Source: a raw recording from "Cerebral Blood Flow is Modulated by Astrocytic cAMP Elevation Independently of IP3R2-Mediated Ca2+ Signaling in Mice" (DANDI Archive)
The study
Astrocytes wrap the brain's blood vessels. The authors ask whether raising astrocyte cAMP changes vessel diameter, and whether this needs calcium release through the IP3 receptor type 2 (IP3R2). bPAC, a bacterial enzyme that makes cAMP under blue light, was expressed in mouse cortical astrocytes by AAV. Astrocyte cAMP, astrocyte calcium or labelled plasma was imaged.

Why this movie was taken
It is one of a set of one-photon macroscope recordings in awake IP3R2 knockout and wild-type mice given a 1 s blue-light pulse. This is a male knockout, 15 weeks, somatosensory cortex from above. Left: Pink Flamindo fluorescence in astrocytes (brighter when cAMP rises); vessels are dark. Right: smoothed change from the first 18 s, -12% (black) to +12% (white), mid-grey none. Clip 0 to 119.2 s, 150 frames about 0.8 s apart, each averaging 4 raw frames. It is an excerpt of a longer recording. Blue light: 18.9 to 19.9 s; the even flash then is light leak. Single cells are not resolved. Blood volume, movement and bleaching also alter brightness; motion and bleaching are uncorrected. Scale not recorded; orientation may be rotated or mirrored.

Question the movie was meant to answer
Without IP3R2, does the astrocyte cAMP signal, or the look of the vessels, change after the blue-light pulse, and if so when and where?

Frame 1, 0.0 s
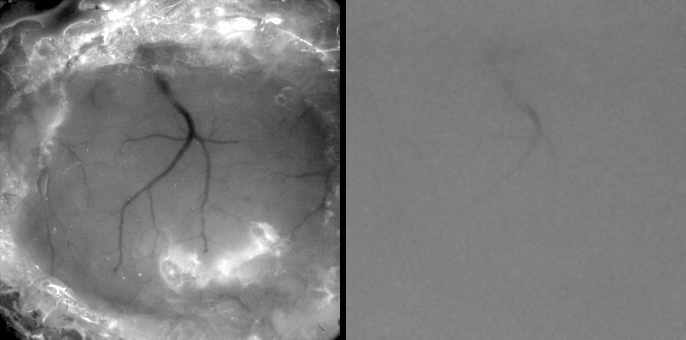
The astrocytes of this awake mouse's somatosensory cortex are at rest before the light pulse, with Pink Flamindo close to its baseline across the window: the change map is almost evenly neutral. Their endfeet wrap the vessels that penetrate and ramify in the cortex, placing them to influence the smooth muscle and pericytes that set vessel diameter. Astrocyte cAMP normally rises when transmitters such as noradrenaline act on Gs-coupled receptors; here bPAC will make it directly under blue light. Because IP3R2 is the main route for IP3-driven calcium release in astrocytes, the knockout tests whether cAMP can act on vessels without that release.

The surface vessels appear dark because haemoglobin absorbs light and blood carries no sensor. One large trunk splits into finer branches; its shape alone does not say whether it is an artery or a vein, though its breadth and darkness perhaps suggest a vein. It is already slightly darker than its own 18 s average, so it probably holds a little more blood now than later in the baseline, as expected from spontaneous vascular fluctuation in an awake animal, although a small brain movement could look similar. The intense patch beyond the branches may be strong expression or altered tissue, so its brightness alone does not mean high cAMP.

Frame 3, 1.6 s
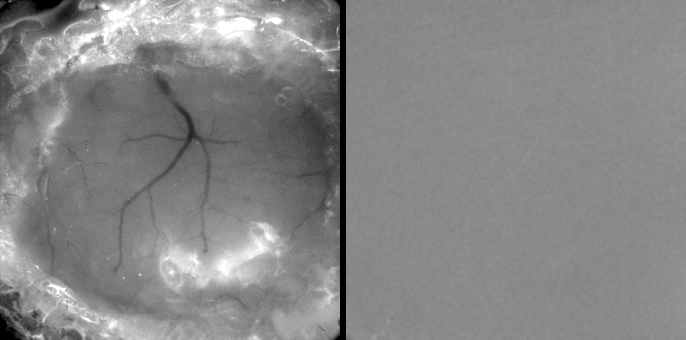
The large surface vessel returns to its baseline look: its trunk and main branches, still slightly darker than average at 0.8 s, no longer stand out from the surrounding cortex in the change map at 1.6 s. The vessel therefore probably gave up a little extra blood as its tone or venous filling drifted, as happens spontaneously in awake animals. Its trunk also narrows by about 6% next to the main fork, a small change that supports a real loss of blood volume over a brain shift settling back.

Over the last 0.8 s the whole field also brightens by roughly 1 to 2%, ending just above baseline. This rise is nearly even and includes the tissue outside the window, so it is unlikely to be astrocytes making cAMP; a change in illumination or detection is more likely, perhaps with some blood-volume contribution. No blue light has been given, so these fluctuations set the background against which any bPAC response must be judged.

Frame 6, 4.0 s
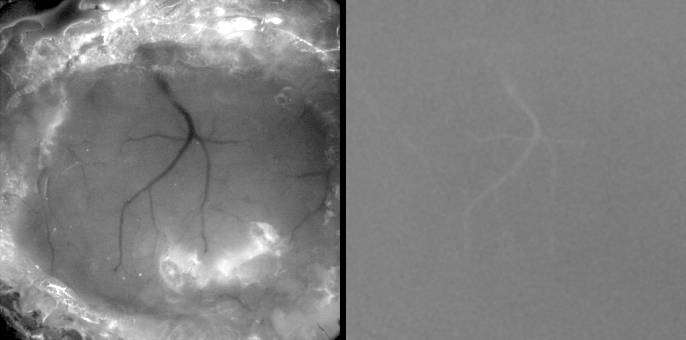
The large surface vessel goes from neutral to slightly brighter than its baseline, so it probably now holds a little less light-absorbing blood. The change is barely visible along the trunk at 2.4 s, and by 3.2 s it is clear along the trunk and already present in the main branches. At 4.0 s it still follows the whole tree, with the trunk just under 1% and the branches about 0.5% above the surrounding cortex. A thin vessel to one side also seems to lighten faintly. The trunk is slightly narrower at 2.4 to 3.2 s than at the start, which fits a real fall in blood content. The tree thus continues the swing from its darker start, as expected of spontaneous vasomotion or arousal-related tone. Such a quick reversal does not settle artery or vein: arteries change fast, but large draining veins of awake mice can also lose blood within seconds, for instance when the animal starts to run (PMC11931294). The brightening lies along the vessels without a matching dark edge, which argues against a sideways shift.

The tissue meanwhile drifts evenly back to about neutral, so astrocyte cAMP shows no localized rise. With no blue light yet, this vessel change is unprompted and cannot be attributed to bPAC.

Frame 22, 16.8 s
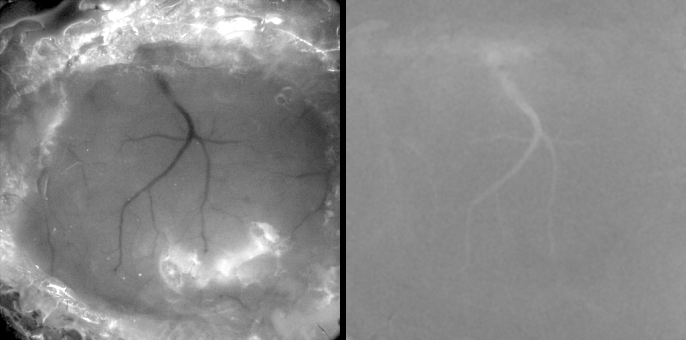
The surface vessel tree probably takes up blood, returns to baseline, then loses more than at any earlier point, still without blue light. By 6.4 s the trunk and main branches have reversed to darker than baseline. They stay faintly dark at 8.0 and 10.4 s and are almost neutral from 12.8 to 14.4 s, except for a thin bright line along the trunk. By 16.8 s the whole tree is bright, with the trunk about 3 to 4% above baseline. The trunk also narrows: next to the main fork it is about 12% thinner at 15.2 to 16.8 s than at 6 to 11 s, while any change in the finer branches is too small to resolve. This is a real constriction or partial emptying. It fits arterial tone changing with arousal, and equally the fast blood loss from large draining veins at the start of running (PMC11931294), so the vessel's identity stays open.

The surrounding cortex dims and brightens with the vessels, by only 1 to 2%. Shared blood-volume change could do this, but the late diffuse brightening also spans the window margin near the trunk, so vessels above the cortex or a small movement may contribute. Nothing isolates an astrocyte cAMP rise, and bPAC cannot be the cause; a similar vessel change after the pulse would not by itself show a cAMP effect.

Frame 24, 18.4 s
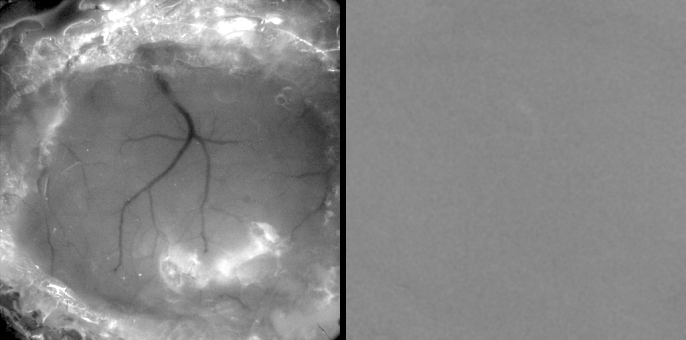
The surface vessel tree probably refills, ending its strongest swing so far about half a second before the blue-light pulse. At 17.6 s the outer branches have lost about half of their brightening while the trunk and main fork stay clearly brighter than baseline; by 18.4 s only a trace remains along the trunk. The trunk next to the fork re-widens by about 8% over the same 1.6 s but is still slightly thinner than its earlier baseline. The recovery is therefore a partial re-dilation or refilling after a brief constriction, perhaps driven by arousal. Arterial smooth muscle relaxing could be this quick, as could blood returning to a draining vein.

The diffuse glow at the window margin also fades, mostly by 17.6 s and ahead of the trunk, so movement or vessels above the cortex may have contributed to the episode.

The cortex is nearly even and close to baseline, with no localized astrocyte cAMP rise. Its slight overall lift from 17.6 to 18.4 s is within earlier fluctuations. The pulse therefore arrives at a nearly neutral map, but just after an unprompted vascular swing and while the trunk is still a little narrow.

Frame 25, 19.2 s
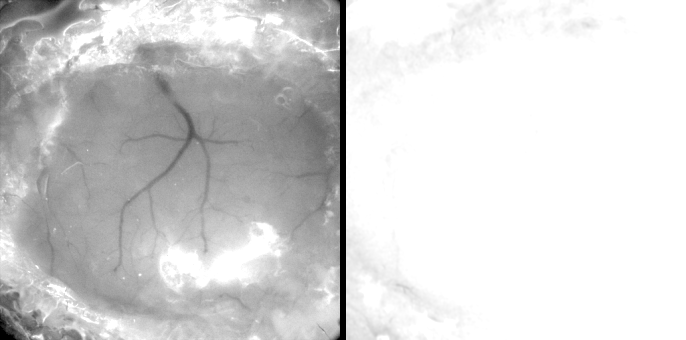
The astrocytes are now under blue light, so bPAC in those expressing it is presumably turning ATP into cAMP, but this frame cannot show it. Window and margin brighten together within one 0.8 s step, driving the change map past its +12% ceiling almost everywhere. That is the light leak; the less saturated patches along the margin probably reflect uneven leak over differing starting brightness, not local differences in cAMP.

From other work, bPAC switches on quickly but stays active for some seconds after the light ends, so cAMP should keep accumulating beyond the pulse. A real Pink Flamindo rise would therefore have to outlast the flash.

The surface vessels keep their branching and approximate width, with no visible constriction or dilation. A short stretch of the upper trunk looks paler than before, but added light lowers vessel contrast, so this is not evidence that blood has left it.

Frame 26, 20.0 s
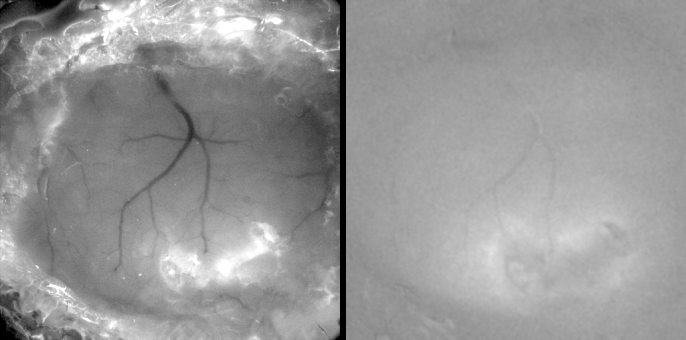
Astrocytes around the intense patch have probably begun to accumulate cAMP, giving the first localized signal to outlast the flash. With the blue light just off, Pink Flamindo forms a halo about 7 to 8% above baseline around the patch, fading into a cortex raised by roughly 4%. This placement favours the patch as a centre of strong expression, where bPAC could make the most cAMP. Its core changes less, perhaps because a high or unresponsive baseline dilutes the fractional change. One alternative is that blue light itself briefly brightens the sensor, as it does some other mApple-based sensors for hundreds of milliseconds (PMC11095934). In cultured cells, blue light without bPAC raised Pink Flamindo little (PMC5544736), which weakens this alternative but does not exclude it here; a sustained or growing halo would argue against it. The margin is also raised by almost 2%, so part of the diffuse lift is probably not cAMP.

The vessel branches brighten too, but by slightly less than the tissue, as expected where blood carries no sensor and only blurred light from surrounding astrocytes reaches the camera. The trunk's width is unchanged, so dilation is not shown.

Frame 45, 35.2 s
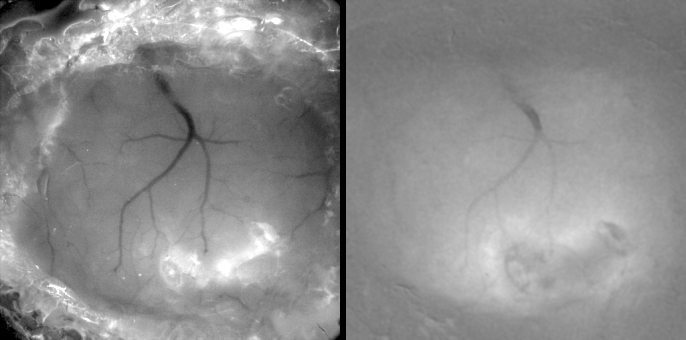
The astrocytes keep a raised cAMP level without IP3R2, as expected if bPAC makes it directly. The Pink Flamindo halo around the patch strengthens to roughly 9 to 10% by 24.8 to 27.2 s, then eases to about 7 to 8% at 35.2 s. The cortex beyond stays about 3 to 4% up, while the margin falls back toward baseline by 22.4 s. Persistence for 15 s makes brief blue-light brightening of the sensor an unlikely explanation, and the confinement to the window argues against a uniform illumination change. The patch core rises only about half as much as the halo.

The vessel trunk meanwhile dilates. Next to the main fork it widens on both sides, from slightly below its baseline width at 22.4 s, to about 7% above by 30.4 s and 15% above at 35.2 s, beyond its range before the pulse, and it darkens below baseline there as it holds more blood. Defocus would make it paler and blur its branches as well, which does not happen. The branches stay within a few percent of their width; they are darker than the cortex by only about 1%, much of it brighter tissue around unlabelled blood. The tree nearly blends in at 32.8 s without a matching loss of the halo, so short swings in tone do not follow cAMP. The slow widening comes after the cAMP rise, which is compatible with an astrocyte effect, but recovery from the earlier constriction, arousal or slow venous filling could also produce it.

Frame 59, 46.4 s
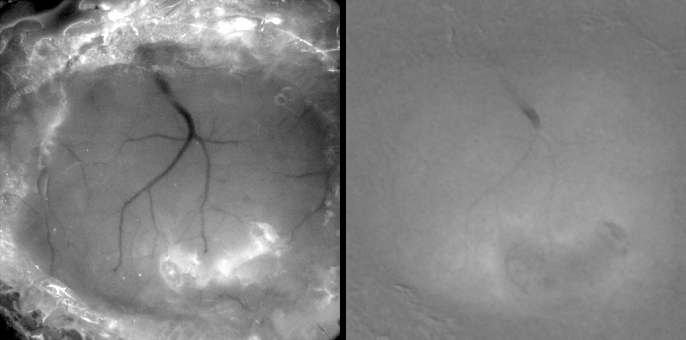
The astrocytes' cAMP is probably now falling as bPAC activity lapses and phosphodiesterases break cAMP down. The Pink Flamindo halo fades gradually from about 7% to a little over 3% above baseline while keeping its place around the patch, and the cortex beyond drops to roughly 1%. Some of this is not cAMP: the last step, 44.8 to 46.4 s, dims the whole field, margin included, and bleaching or more blood could add to the loss. The halo's contrast with the cortex also shrinks, however, by about half by 44 s, which a uniform change would not explain well.

The vessel trunk next to the main fork stays dilated, about 15% wider than before the pulse from 36 to 41 s, easing to about 8 to 10% around 42 to 44 s and back to 15% by 46.4 s. Its dark stretch is thus a wider, more blood-filled segment, and it persists while the branches come and go: they blend into the tissue by 42.4 to 44.8 s, with thin bright lines at the fork, then darken again by 46.4 s without a clear change in width. The quick swings resemble those before the pulse; the sustained widening lies beneath them. It outlasts the fall of the halo so far, so it does not simply track cAMP, and a slower downstream effect cannot be told from an arousal-linked or venous change.

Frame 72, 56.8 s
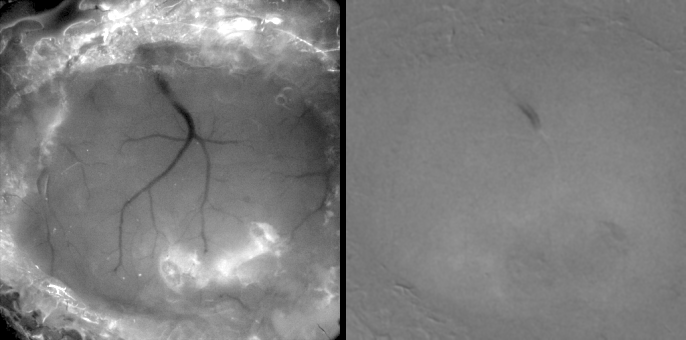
The astrocytes' cAMP is probably approaching its resting level, about 37 s after the pulse, as breakdown outpaces whatever bPAC activity remains. The Pink Flamindo halo is at roughly 3% through 48.0 to 49.6 s, then weakens to about 1% by 56.8 s, while the cortex beyond nears baseline. The halo also loses contrast against both the cortex and the weakly responding patch core, which supports a local cAMP fall; bleaching or added blood may still exaggerate the decline.

The vessel trunk remains dilated even as the halo disappears: next to the main fork it is about 15 to 17% wider than before the pulse through most of the interval and about 17% wider at 56.8 s. The branches keep their width and follow quicker swings, darkening briefly at 48.0 s, blending into the tissue by 51.2 s and showing faint bright lines around the fork at 55.2 to 56.0 s. The trunk's dark stretch is therefore a lasting increase in its blood content, separate from these short swings. Because it holds while cAMP falls, either dilation lags cAMP by tens of seconds or something else, such as a drop in arousal or slow venous filling, sustains it.

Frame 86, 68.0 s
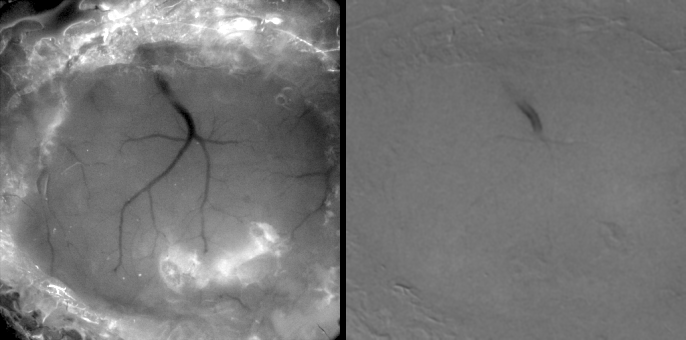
The astrocytes' cAMP has probably fallen close to rest about 42 s after the pulse. The Pink Flamindo halo is only a trace at 58.4 s and cannot be told from the surrounding cortex by about 61 to 62 s. The whole field, margin included, ends about 1 to 2% below baseline, so bleaching or added blood probably contributes; the lost halo contrast is better evidence for cAMP breakdown.

The vessel trunk reaches its greatest width after the halo has gone. Next to the main fork it is about 20% wider than before the pulse at 60.0 s, shrinks to about 11% when the whole tree loses blood at 61.6 s, and widens again to roughly 20 to 25% at 68.0 s, where it is also darkest. The branches, whose width stays within a few percent, are slightly dark at 58.4 to 60.8 s, brighten together by 62.4 s, fade by 66.4 s and are faintly dark at 68.0 s. The margin glow near the trunk returns with the bright phase, as in the episode before the pulse, so this is probably a recurring arousal- or movement-linked loss and regain of blood laid over the slower dilation.

Dilation of the trunk is thus shown, but not its cause. A peak nearly 50 s after the pulse, when local cAMP looks close to rest, would need a slow downstream step; in other work, falling asleep dilates cortical arterioles several times more than sensory stimulation (PMC7758068), so drowsiness is a serious alternative.

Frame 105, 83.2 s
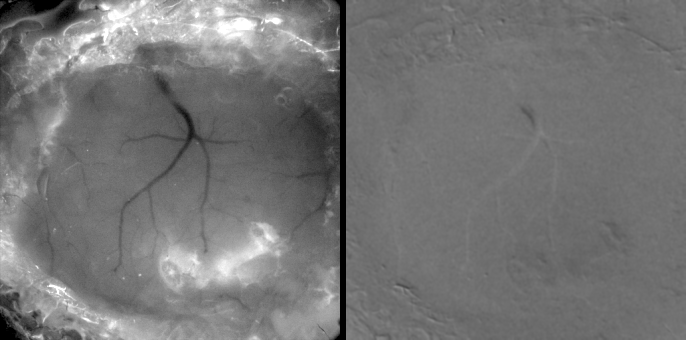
The astrocytes around the patch no longer show raised cAMP: where the Pink Flamindo halo was, signal is within a fraction of a percent of the surrounding cortex, and the patch core sits slightly below it, faintly from 72.8 s and still at 83.2 s. The whole field, margin included, has also drifted about 1 to 2% below baseline. Bleaching is the simplest reading, and would cost most where sensor supplies most of the light; a true cAMP undershoot is possible but not shown. Bleaching would also make the earlier cAMP fall look somewhat faster than it was.

The vessel trunk begins to narrow from its peak. Next to the main fork it is about 14% wider than before the pulse at 72.0 s, varies between about 14 and 18% until 81.6 s, and is about 10% wider at 83.2 s, with its dark stretch weakening in step. The tree keeps swinging on top of this: the branches turn bright from 71 to 76 s with a brief pause near 74 s, fade by 77.6 to 80.8 s and brighten again by 83.2 s. In other work, vasomotion of 0.05 to 0.25 Hz in awake mice starts in arterial walls and reaches veins within about 0.3 s (PMC12361817), so the tempo fits but does not say which vessel this is. Swings continuing after the halo has gone argue against cAMP as their driver.

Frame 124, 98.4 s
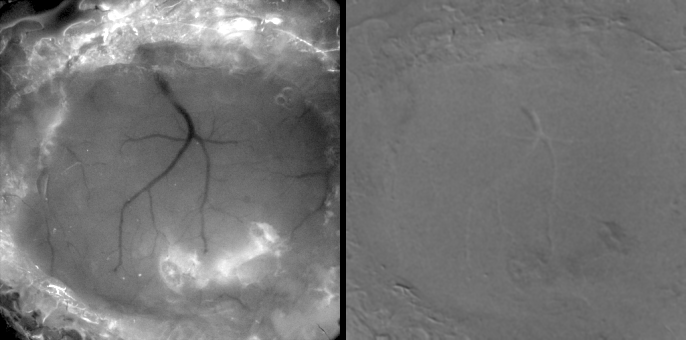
The vessel trunk completes its return to its width before the pulse, more than 70 s after blue light and with no halo left. Next to the main fork it is still about 11% wide at 85.6 s, 4% at 91.2 s, and within about 2% of baseline from 93.6 to 98.4 s. The rest of the tree goes through another loss and regain of blood meanwhile. Its branches almost blend into the cortex by 85.6 s, the fork brightens by 91.2 s, and by 92.0 to 93.6 s the whole tree is bright, with the glow at the margin near the trunk again. Only thin bright lines remain at 96.0 to 98.4 s. Bright phases near 63, 76, 83 and 93 s, 7 to 13 s apart, roughly fit spontaneous vasomotion near 0.1 Hz, though the margin glow means movement may contribute.

By 96.0 to 98.4 s the trunk carries a dark edge beside a bright one. With its width back to baseline, this residue fits a small slow shift of the brain under the window; the shift is far too small to have produced the earlier widening.

The astrocytes show no renewed cAMP rise: Pink Flamindo in the patch stays slightly below the cortex, and the field remains about 1 to 2% below baseline, consistent with bleaching.

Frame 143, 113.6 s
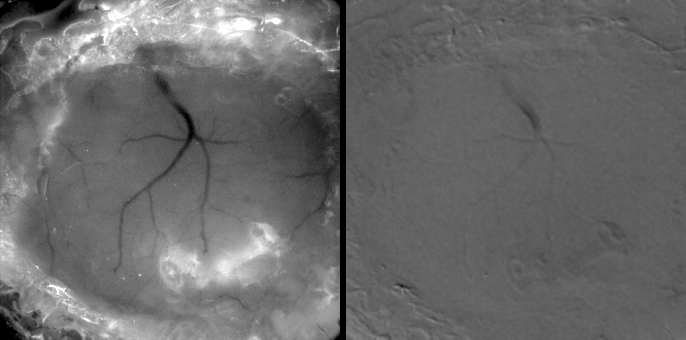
The vessel trunk dilates a second time, with no blue light to prompt it. Next to the main fork its width stays within about 6% of baseline until 109 s, then reaches about 10 to 12% above by 110.4 to 111.2 s and 15% above at 113.6 s, as its dark stretch deepens and the side branches turn dark too. It is again clearly dark against the cortex, though less so than at 68 s. The approach is uneven: the trunk darkens slightly by 100.8 s, lightens around 103.2 s as bright lines return to the fork, darkens again by 105.6 s and eases by 108.8 s. Its earlier bright edge is lost as it fills, as a wider vessel would do.

The cortex and margin dim together, mostly after 108.8 s, to about 3% below baseline. That is too abrupt for bleaching alone; more blood in the field, illumination or movement probably contributes.

The astrocytes show no renewed cAMP halo. A dilation that starts 90 s after the pulse without any cAMP signal shows that this vessel can widen by such an amount on its own, so the earlier dilation cannot be credited to bPAC from timing alone.

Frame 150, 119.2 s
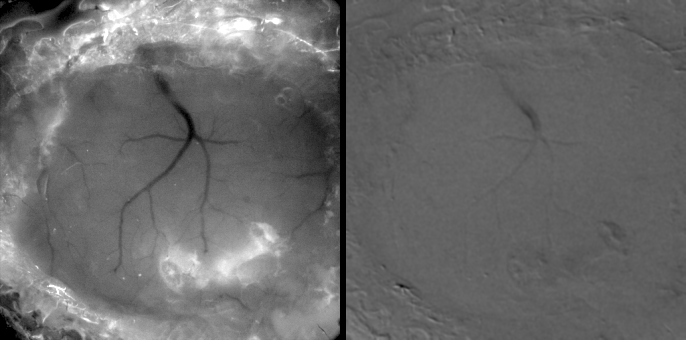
The vessel trunk stays dilated and blood-filled to the end, with a small fluctuation on top. Next to the main fork it is about 15 to 17% wider than before the pulse throughout and remains dark. The main branches are faintly dark through 116.8 s, nearly vanish at 117.6 to 118.4 s as the cortex lightens slightly, and one darkens again at 119.2 s. These quick reversals are no larger than those before the pulse, and the branches' width is unchanged within a few percent. The dilation is therefore real but confined, at this resolution, to the trunk, and no cAMP signal accompanies it.

The astrocytes make no second cAMP rise: Pink Flamindo stays a few percent below baseline. Small dark features at the patch edges, with similar relief along the margin, suggest a slight lasting shift as well as bleaching.

Overall, this knockout shows a localized, reversible rise around the patch, strongest within about 8 s of the pulse and gone by about 61 s. bPAC can therefore probably raise astrocyte cAMP without IP3R2. The trunk dilated slowly afterwards, peaking near 68 s and recovering by 94 s, but a second unprompted dilation at the end means this recording alone cannot settle whether cAMP caused the first.

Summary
Astrocytes wrap cortical vessels with endfeet and can influence the smooth muscle that sets vessel tone. Here blue light makes bPAC produce cAMP inside them, and Pink Flamindo reports it, in a mouse lacking IP3R2. Before the pulse the astrocytes show no localized cAMP rise, while the surface vessel tree swings without prompting: darker than baseline at 0 s, bright with a trunk about 10% narrower at 16.8 s, nearly neutral by 18.4 s. Light leak hides everything at 19.2 s. From 20.0 s the astrocytes around the intense patch show a halo of raised signal, about 9 to 10% above baseline at 24.8 to 27.2 s and still clear at 35.2 s, with a weaker rise of 3 to 4% across the window. It fades to a little over 3% by 46.4 s and is gone by about 61 s, probably as phosphodiesterases break cAMP down, with bleaching adding to the loss. The vessel trunk dilates more slowly: about 15% wider by 35 s, 20 to 25% at 68 s, back near baseline by 94 s, and about 15% wider again from 113 s. The branches swing in brightness throughout but keep their width.

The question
The astrocyte cAMP signal probably does rise without IP3R2: it is strongest around the patch and weaker across the window, begins by 20.0 s, and is gone by about 61 s. The 35.2 s frame, set against 18.4 and 83.2 s, shows this best, since the rise outlasts the flash and stays largely inside the window. Blue light alone changed Pink Flamindo little in cultured cells (PMC5544736), but a control without bPAC is still needed here.

The look of the vessels changes too. The trunk next to the main fork widens and darkens from about 25 s onward, more than in its swings before the pulse, and too much for the small drift of the brain; defocus would have made it paler. Whether cAMP causes this is not settled. The dilation peaks after the halo has gone and recurs near 113 s without light or cAMP. In a companion recording of this mouse the same segment first narrowed, then widened by about 15% near 60 s and recovered, so a delayed response is possible. In two wild-type recordings, large trunks widened late or not at all. Slow recovery from constriction, drowsiness and venous filling remain open.

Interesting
1. The patch core rises only about half as much as its surround (35.2 s). The core may be the injection site, with overexpressed or saturated sensor, reactive astrocytes or autofluorescence. The pattern is clear; its cause is uncertain. Histology for bPAC, sensor and GFAP, plus forskolin to test the sensor's remaining range, would separate these.

2. The vessel tree brightens every 7 to 16 s, roughly 0.1 Hz, before and after the pulse. This may be vasomotion or arousal-linked tone that does not require astrocyte IP3R2. I am fairly sure of the swings, less of their rhythm, because movement may contribute. Registered recordings with plasma label, pupil and locomotion tracking in both genotypes would test it.

3. The trunk dilates over tens of seconds while the branches do not measurably change (68.0 s), and does so again at the end (113.6 s). The width change is solid; whether the vessel is an artery or a vein, and whether bPAC contributed, is not. Small branch changes may also be lost to blur. Two-photon diameter measurements along the trunk with arousal tracking, over many trials with and without the light pulse, would decide.

